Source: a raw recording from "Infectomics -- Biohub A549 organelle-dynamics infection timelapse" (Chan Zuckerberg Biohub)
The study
Live A549 human lung adenocarcinoma cells carrying a fluorescent reporter are filmed in 3D on Mantis, a combined label-free and light-sheet microscope, with or without flavivirus. For this marker the conditions are uninfected (6 fields) and Zika virus at MOI 5 (6 fields, another well).

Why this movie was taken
It is one field of the uninfected control; no virus or vehicle was added. Top: fluorescence, green = G3BP1 (cytosolic; gathers in stress granules), magenta = mCherry viral infection sensor. From general knowledge, not the record, such sensors are anchored in the endoplasmic reticulum and move into the nucleus once cut by the viral protease. Bottom: label-free phase, same field, one plane. 66 frames, 30 min apart, 3.5 to 36 h after the other wells were infected (taking the archive's time as that of the first frame); 0.186 µm per pixel. Fluorescence is a projection that may not span the cells' depth, at gamma 0.7 and fixed contrast; the brightest parts can saturate. No bleaching, drift or focus correction. Fields of one well can overlap. The movie was not chosen for its content and may be uneventful.

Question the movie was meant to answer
Without virus, how do the cells, G3BP1 and the sensor look and behave over this period, as a baseline for the infected wells?

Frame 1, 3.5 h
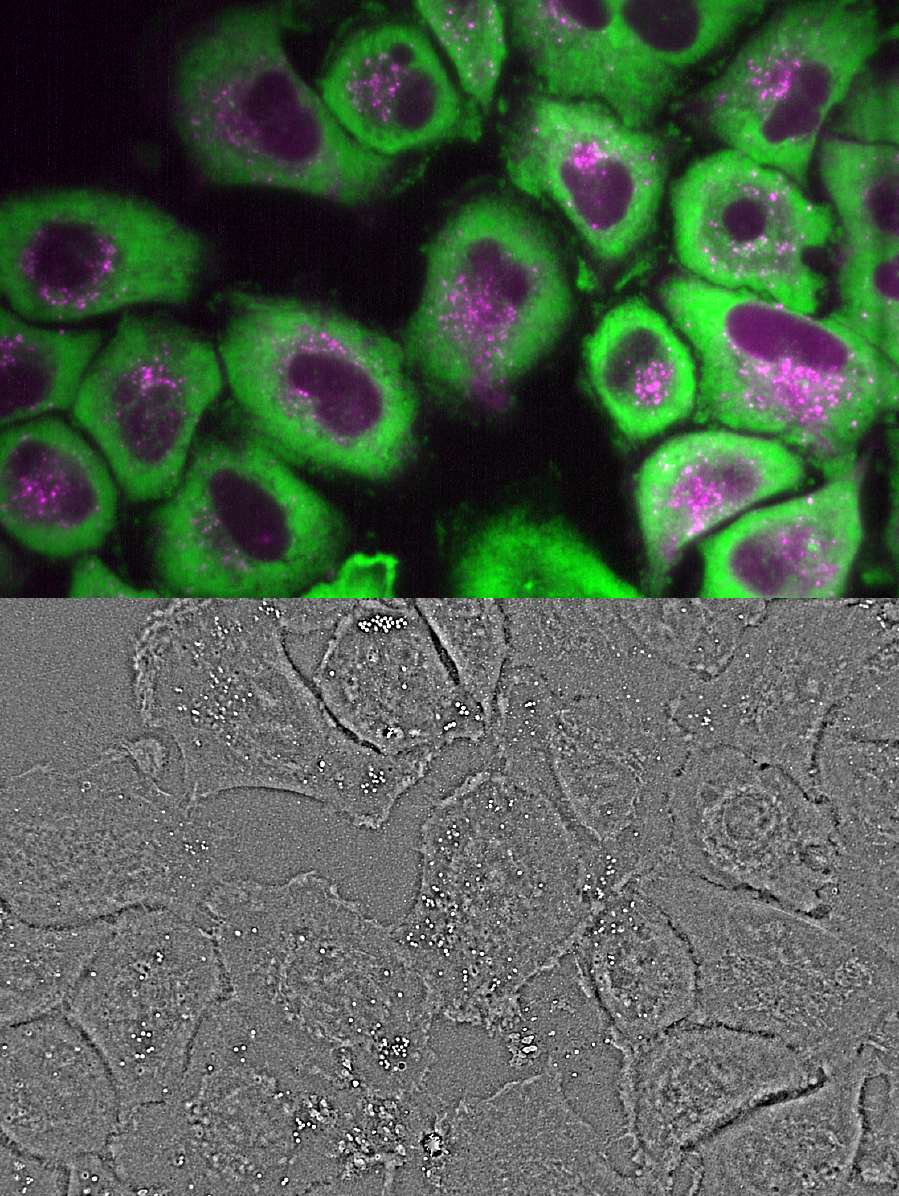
These A549 cells, an epithelial line from human lung adenocarcinoma, are unstressed and subconfluent. They are flattened into a patchy sheet, with neighbours touching along some borders and bare substrate still open for spreading, migration and division.

G3BP1 is an RNA-binding protein. When translation initiation stalls, for example after eIF2α phosphorylation, it normally condenses with the released mRNAs into stress granules. Here it fills the cytosol smoothly, is largely excluded from nuclei and forms no obvious granules, so there is no sign of a stress response. Its level differs between neighbours, probably through uneven expression and cell thickness.

The infection sensor should stay tethered to ER membrane until a flaviviral protease frees its mCherry to enter the nucleus. With no virus present, it lies mostly in perinuclear puncta, clustered to one side of many nuclei. These could be lysosomes or autophagic bodies, where mCherry resists acid and proteolysis, but no marker identifies them. Nuclei already carry a faint, variable signal, so some nuclear mCherry, perhaps with out-of-focus light, belongs to the baseline.

In phase, highly refractile granules, probably lipid droplets or lamellar bodies, cluster in some cells. The movie will test whether growth, crowding or long imaging alone alters either reporter.

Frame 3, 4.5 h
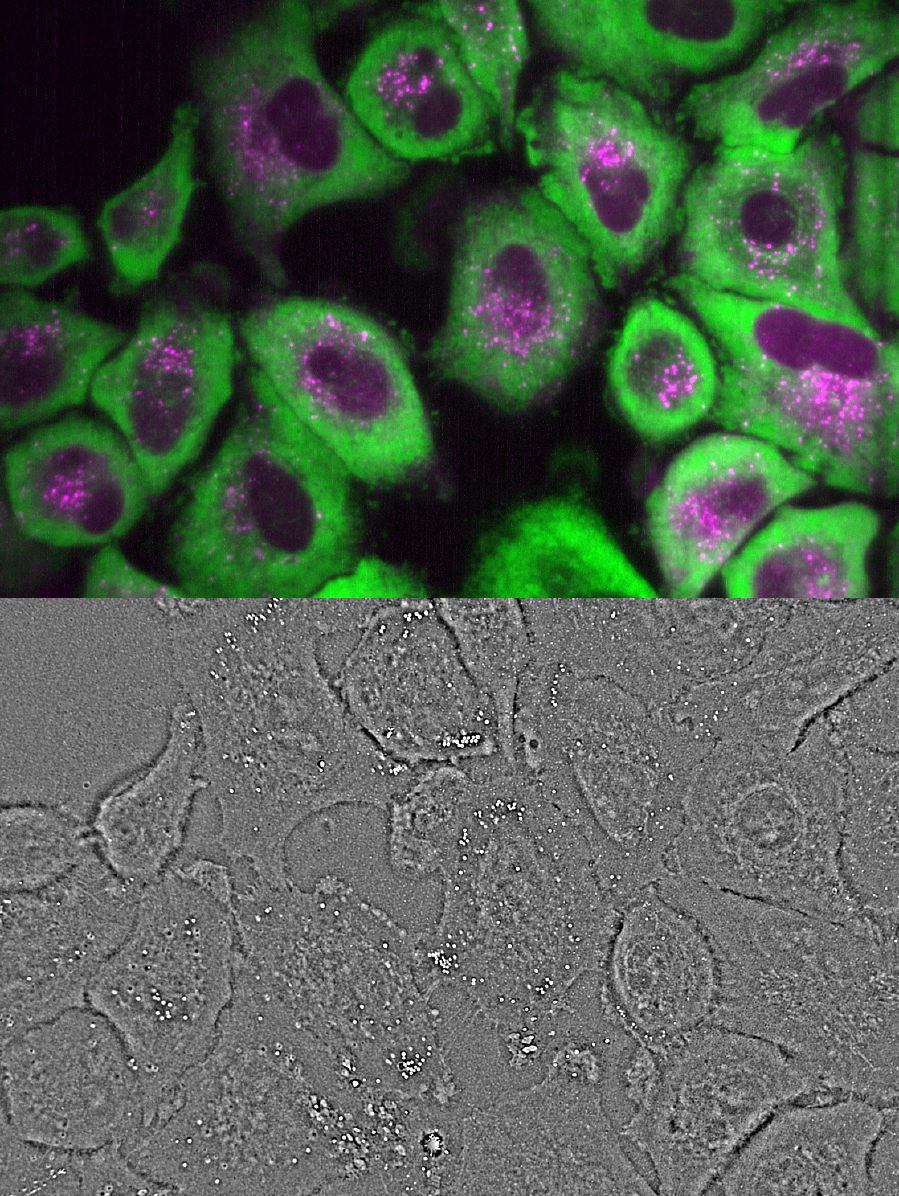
One cell at the open edge of the sheet divides, showing that the uninfected culture is proliferating. It is flat with a defined nucleus at 3.5 h, but by 4.0 h it has rounded up and phase shows a band across its middle, probably the metaphase chromosomes. By 4.5 h two small daughters are respreading, still touching at a narrow point that may be the midbody. Mitotic rounding normally combines loss of adhesion with cortical actomyosin tension and osmotic swelling.

G3BP1 stays smooth through the division and is again excluded from both daughter nuclei, so mitosis has not triggered visible stress granules. The rounded cell's dimness may reflect its height relative to the imaged depth. Both daughters contain sensor puncta, as expected if these compartments are shared out at division, and their nuclei show no obvious gain of mCherry.

Elsewhere, cells remodel their margins; one ragged-edged cell spreads to close a gap beside its neighbours. Sensor puncta rearrange but remain largely perinuclear.

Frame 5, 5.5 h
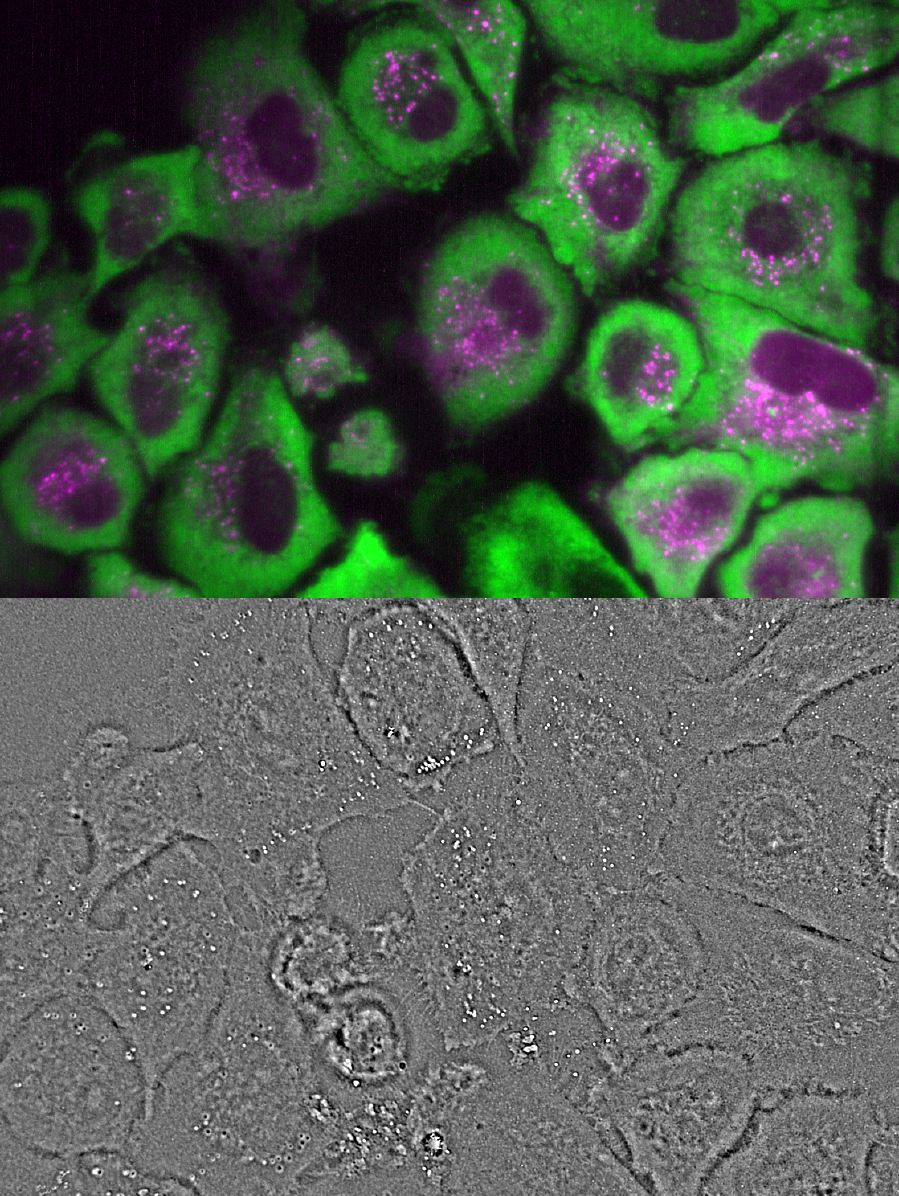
A second cell, in the gap in the sheet, appears to go through mitosis within an hour. At 4.5 h it is flat with a distinct nucleus. By 5.0 h it has pulled in its margins, leaving fine processes that are probably retraction fibres, and G3BP1 signal fills much of the former nuclear area. This suggests the nuclear envelope is breaking down and cytosol is mixing in. By 5.5 h two similar-sized, rounded, rough-surfaced bodies lie side by side, most likely daughters in late cytokinesis with cortical blebbing. Apoptotic fragmentation is less likely given their matched sizes, but respreading will decide.

Both bodies keep sensor puncta, and G3BP1 forms no obvious granules. Entry of cytosol at mitosis could briefly blur the sensor's nuclear readout without protease.

Of the earlier daughters, the one still fully in view flattens and spreads against a large neighbour, rebuilding adhesion within an hour. Interphase nuclei elsewhere show no clear mCherry gain.

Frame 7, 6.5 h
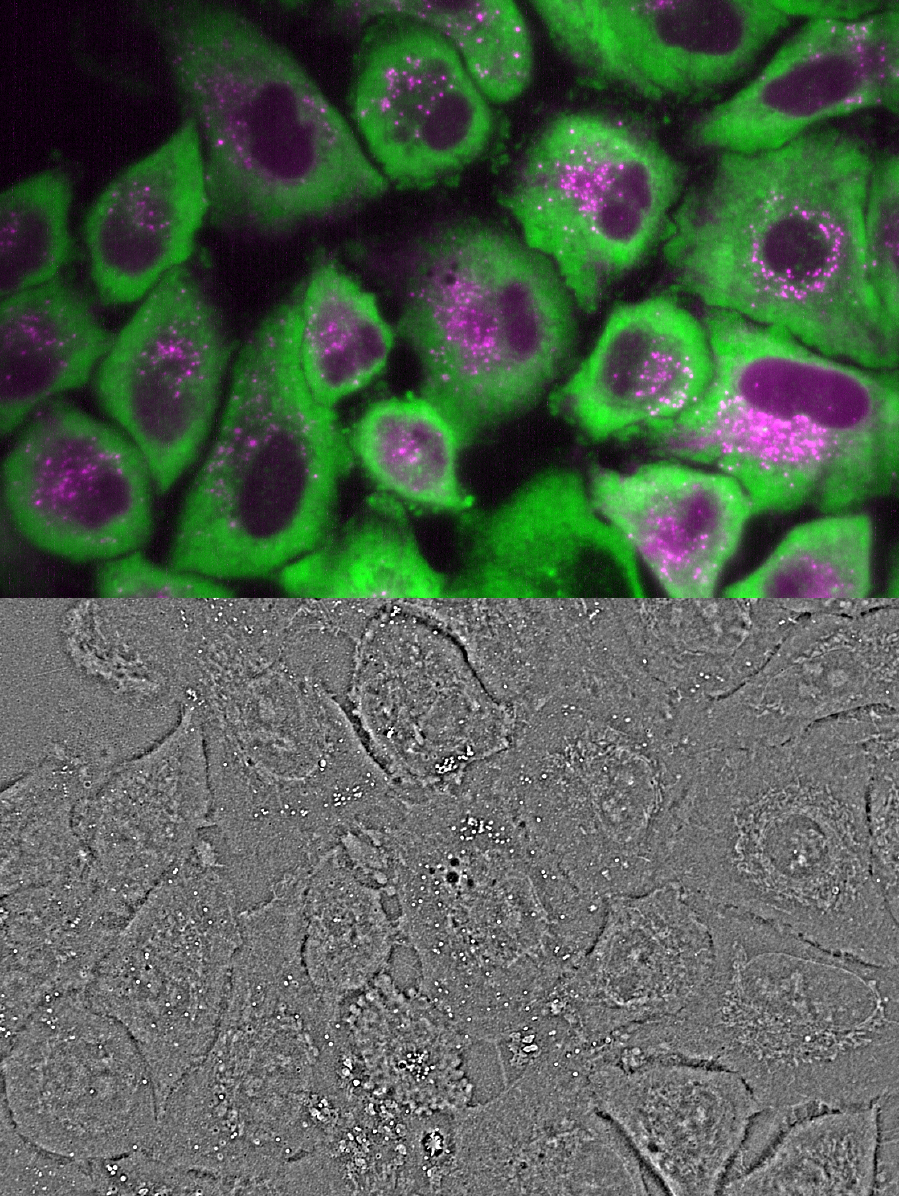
The second division has succeeded: both bodies respread as living daughters with single, G3BP1-excluding nuclei, which rules out the apoptotic alternative. By 6.0 h both have enlarged and their nuclei have reappeared, so the nuclear barrier is rebuilt within about 30 min. They spread unequally. By 6.5 h one lies flat against a neighbour, while its sister stays more compact, with a rough, knobbly surface in phase, probably residual blebs and folded membrane not yet used for spreading.

Sensor mCherry looks hazier over the compact sister's nucleus than over most interphase nuclei. It may be mCherry trapped as the envelope re-formed, or signal from above and below in a thick cell; either way, recent division can mimic weak sensor activation without virus.

The large cell beside them acquires a few round vacuoles by 6.5 h, dark in phase and lacking G3BP1, possibly macropinosomes. G3BP1 otherwise remains smooth, with no obvious stress granules.

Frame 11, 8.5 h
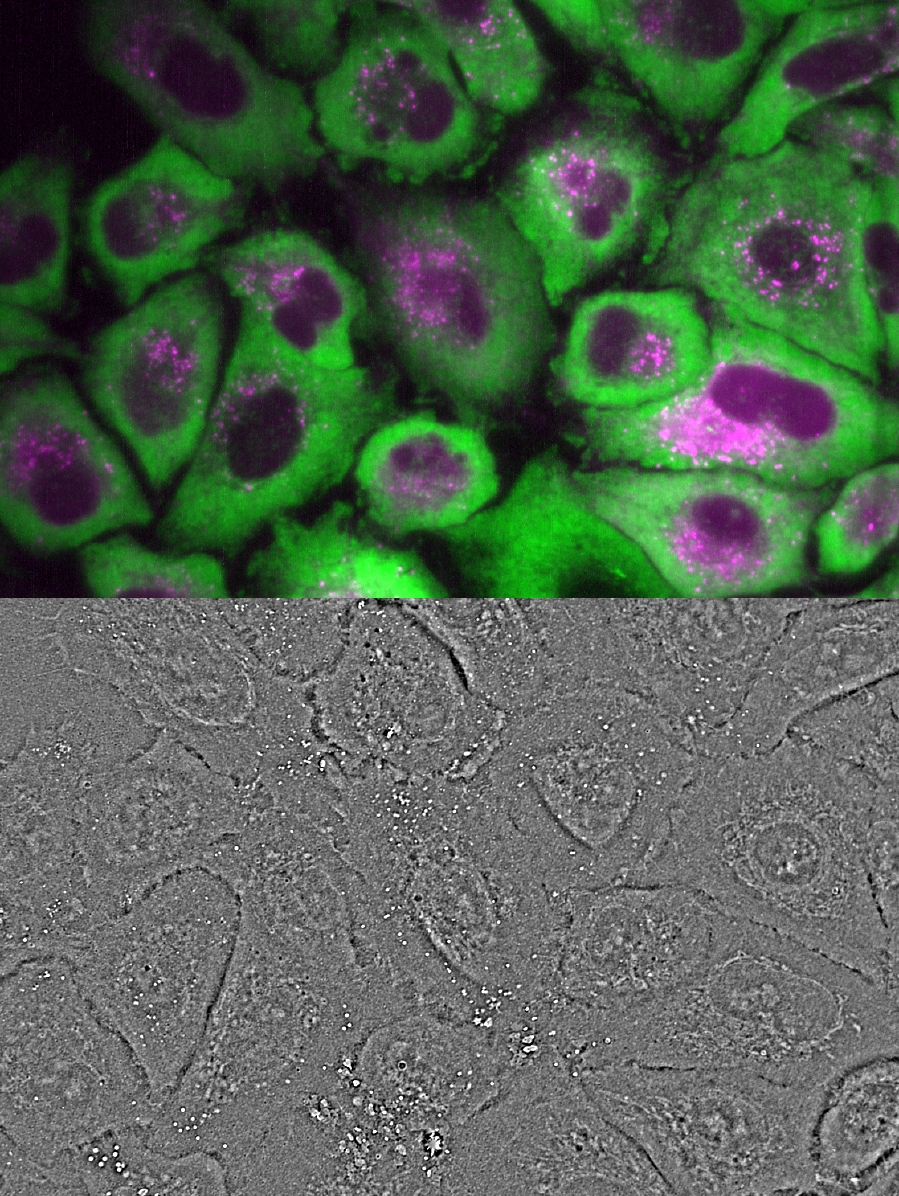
Both daughters of the second division settle into interphase. The compact one loses its knobbly surface by 7.0 h and flattens, consistent with folded membrane being used for spreading. Its sister crawls along the large neighbour behind a ragged leading edge. Both nuclei become clearly lobed, probably an early G1 shape, though aneuploid A549 nuclei can be irregular anyway. As the compact daughter's nucleus resolves, the sensor haze proves to lie largely beside the lobes, so I would correct my earlier reading: much of it was probably perinuclear membrane in a thick cell, not trapped nuclear mCherry.

The large cell's vacuoles shrink and are gone by 8.0 h, as macropinosomes would.

At the field's edge another cell very probably goes through mitosis, although only one product is in view. At 7.0 h sensor puncta ring a dark mass that excludes G3BP1, probably condensed chromosomes; by 7.5 h the cell is round with reporter throughout, and by 8.0 h it is respreading around a re-formed nucleus.

In the cell with the strongest sensor signal, puncta merge into a dense mass beside a newly indented nucleus. That nucleus already carries the most mCherry of those compared at 3.5 h and keeps it at a similar level, so this is its interphase baseline. G3BP1 remains diffuse.

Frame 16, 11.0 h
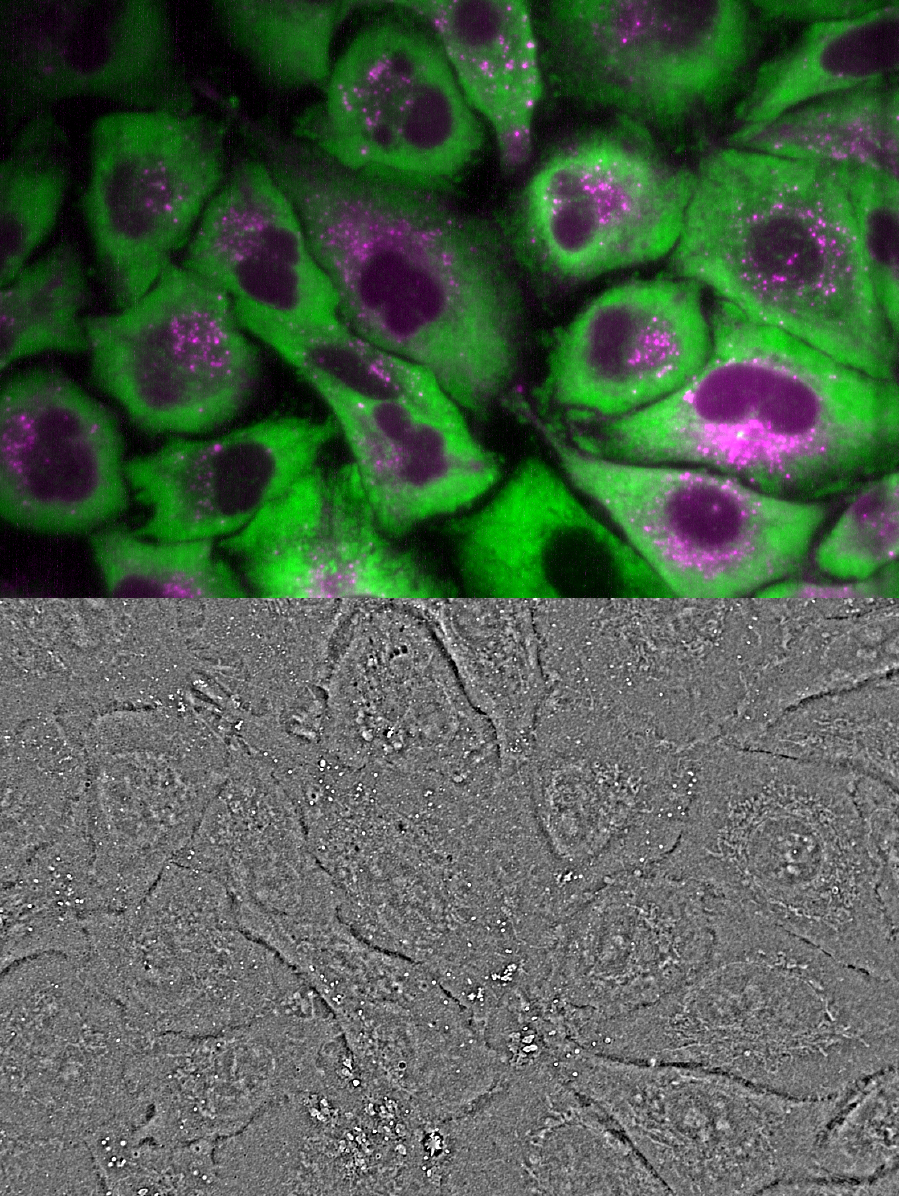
Another interphase cell divides, the large one lying between the two daughters of the second division, and shows again that the uninfected culture keeps cycling. By 9.0 h it has rounded, opening gaps at its neighbours, and G3BP1 floods the former nuclear area. By 9.5 h two daughters have separated, and by 10.0 h both exclude G3BP1 from re-formed nuclei as they respread. One settles between other cells with a narrow nucleus, probably shaped by crowding or elongation. Sensor puncta, sparse at 9.5 h perhaps because the rounded cells exceed the imaged depth, are clear in both daughters by 10.0 h. Neither nucleus then gains obvious mCherry, so this division does not mimic protease activation.

The earlier compact daughter spreads and elongates. In the strongest sensor cell, the dense mass settles into the nuclear indentation, consistent with dynein-driven gathering of endolysosomes near the centrosome, though neither is marked. G3BP1 forms no obvious granules.

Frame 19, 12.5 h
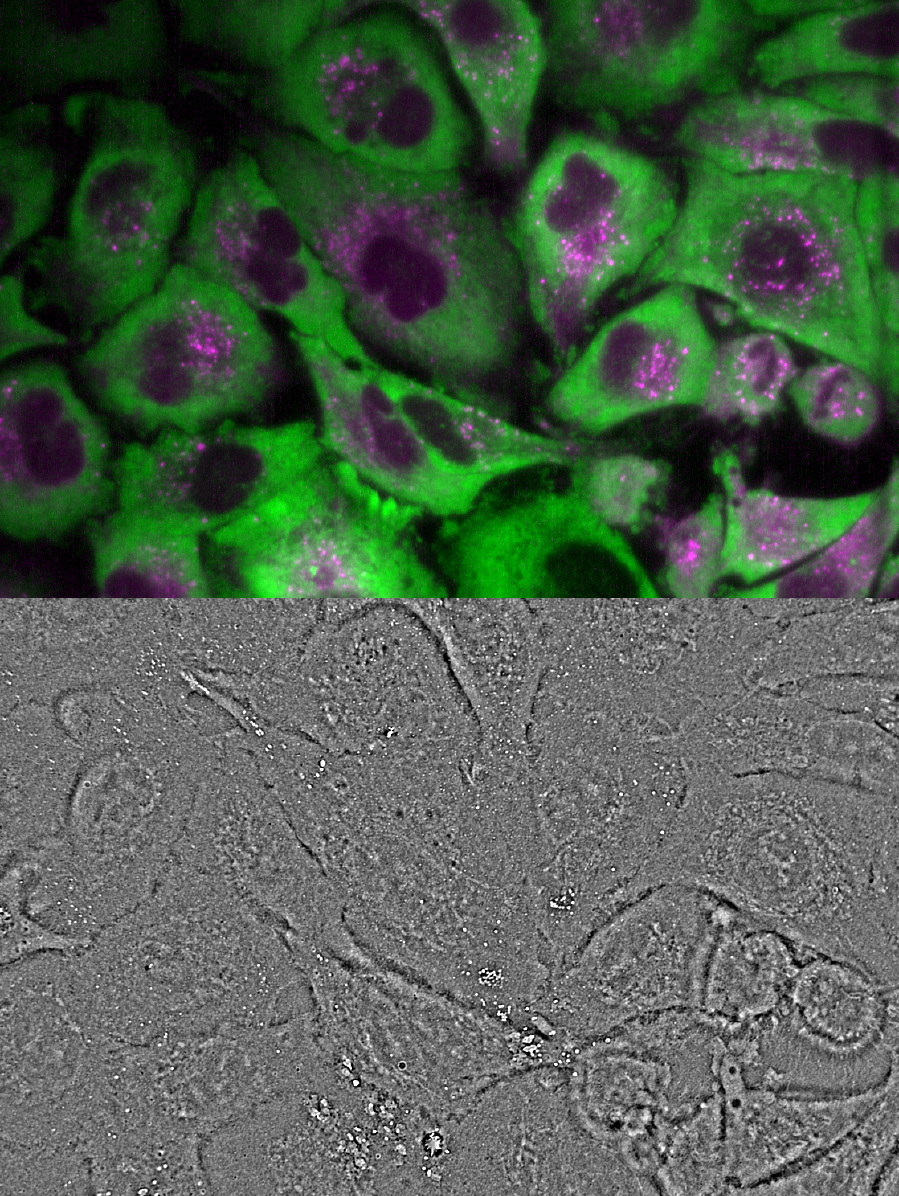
Two neighbouring cells divide almost together, perhaps as sisters with similar cycle timing. One is the strongest sensor cell. Its indented nucleus persists at 11.5 h, but by 12.0 h G3BP1 and puncta occupy the former nuclear area, consistent with nuclear envelope breakdown, and its margins draw in. By 12.5 h two small rounded daughters each hold a bar that excludes both reporters, most likely condensed chromosomes in late anaphase or telophase. The puncta cluster in its nuclear notch may therefore have reflected G2 centrosome organisation.

The cell beside it is further rounded at 12.0 h, with puncta circling a dark centre, probably prometaphase chromosomes. By 12.5 h two rough bodies lie in its place, probably blebbing daughters, pending respreading. One shows few puncta, through uneven sharing or limited imaging depth.

Rounding exposes substrate, and a neighbour extends a tapered process toward the gap. No stress granules appear; whether the new nuclei retain mCherry remains the useful baseline test.

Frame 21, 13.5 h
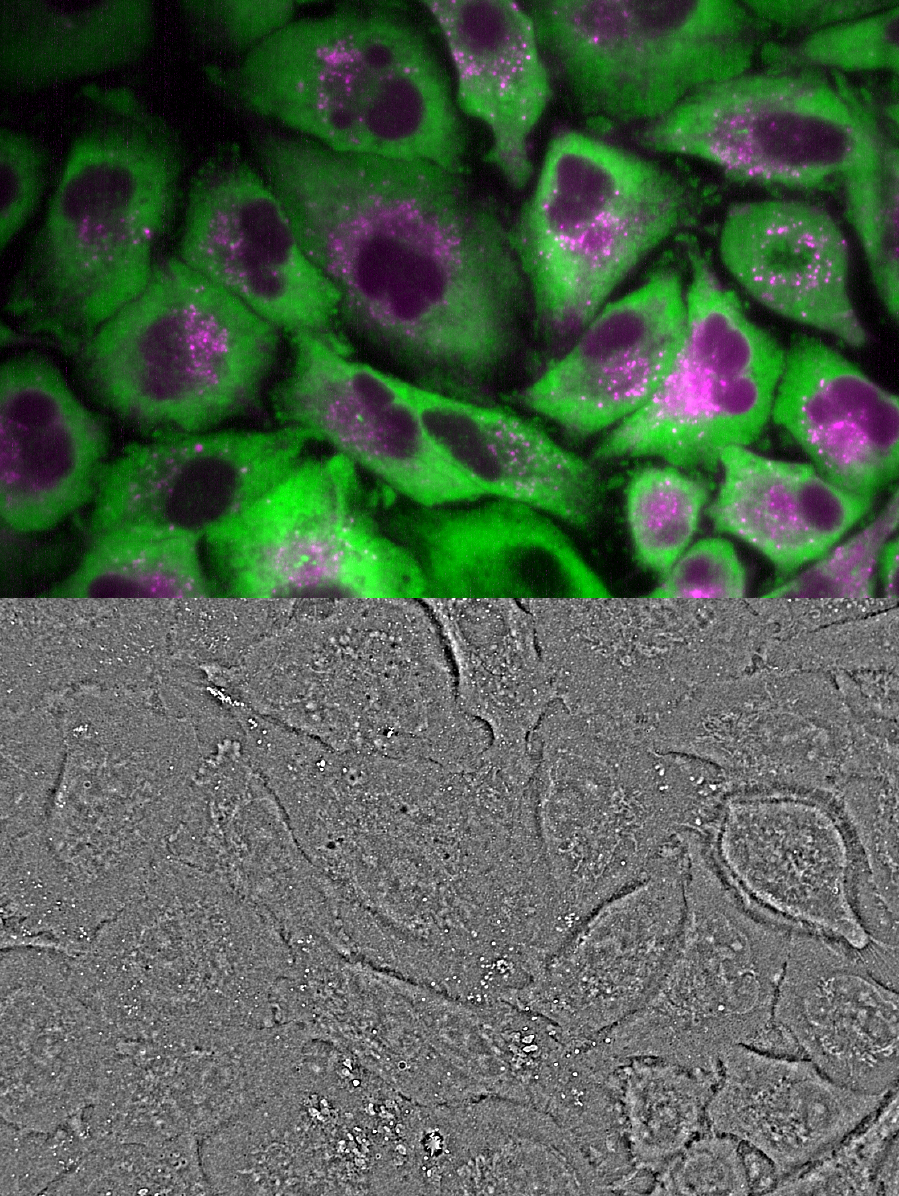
Both divisions now appear to succeed, and another cell enters mitosis. The strongest sensor cell's daughters respread by 13.0 h with lobed nuclei that exclude G3BP1 and dense puncta packed beside them, probably around the centrosome. Their nuclei look hazier with mCherry than most neighbours, and still do at 13.5 h. The mother's nucleus was just as bright in interphase at 11.0-11.5 h, so the daughters have returned to her level and mitotic trapping is not needed to explain it. A nuclear level that follows higher expression fits better, perhaps with some out-of-focus light, so without virus a bright cell can resemble weak activation.

The rough bodies also spread into smooth-edged cells, supporting cytokinesis over death. The one that had few puncta shows a clear cluster by 13.0 h, so limited imaging depth now explains its earlier sparsity better than unequal inheritance.

The large flat cell above them keeps its nucleus at 13.0 h, then by 13.5 h pulls in from its neighbours, leaving a tapered process. G3BP1 enters its nuclear area, and puncta ring a small dark centre, probably condensed chromosomes in prometaphase. No stress granules form.

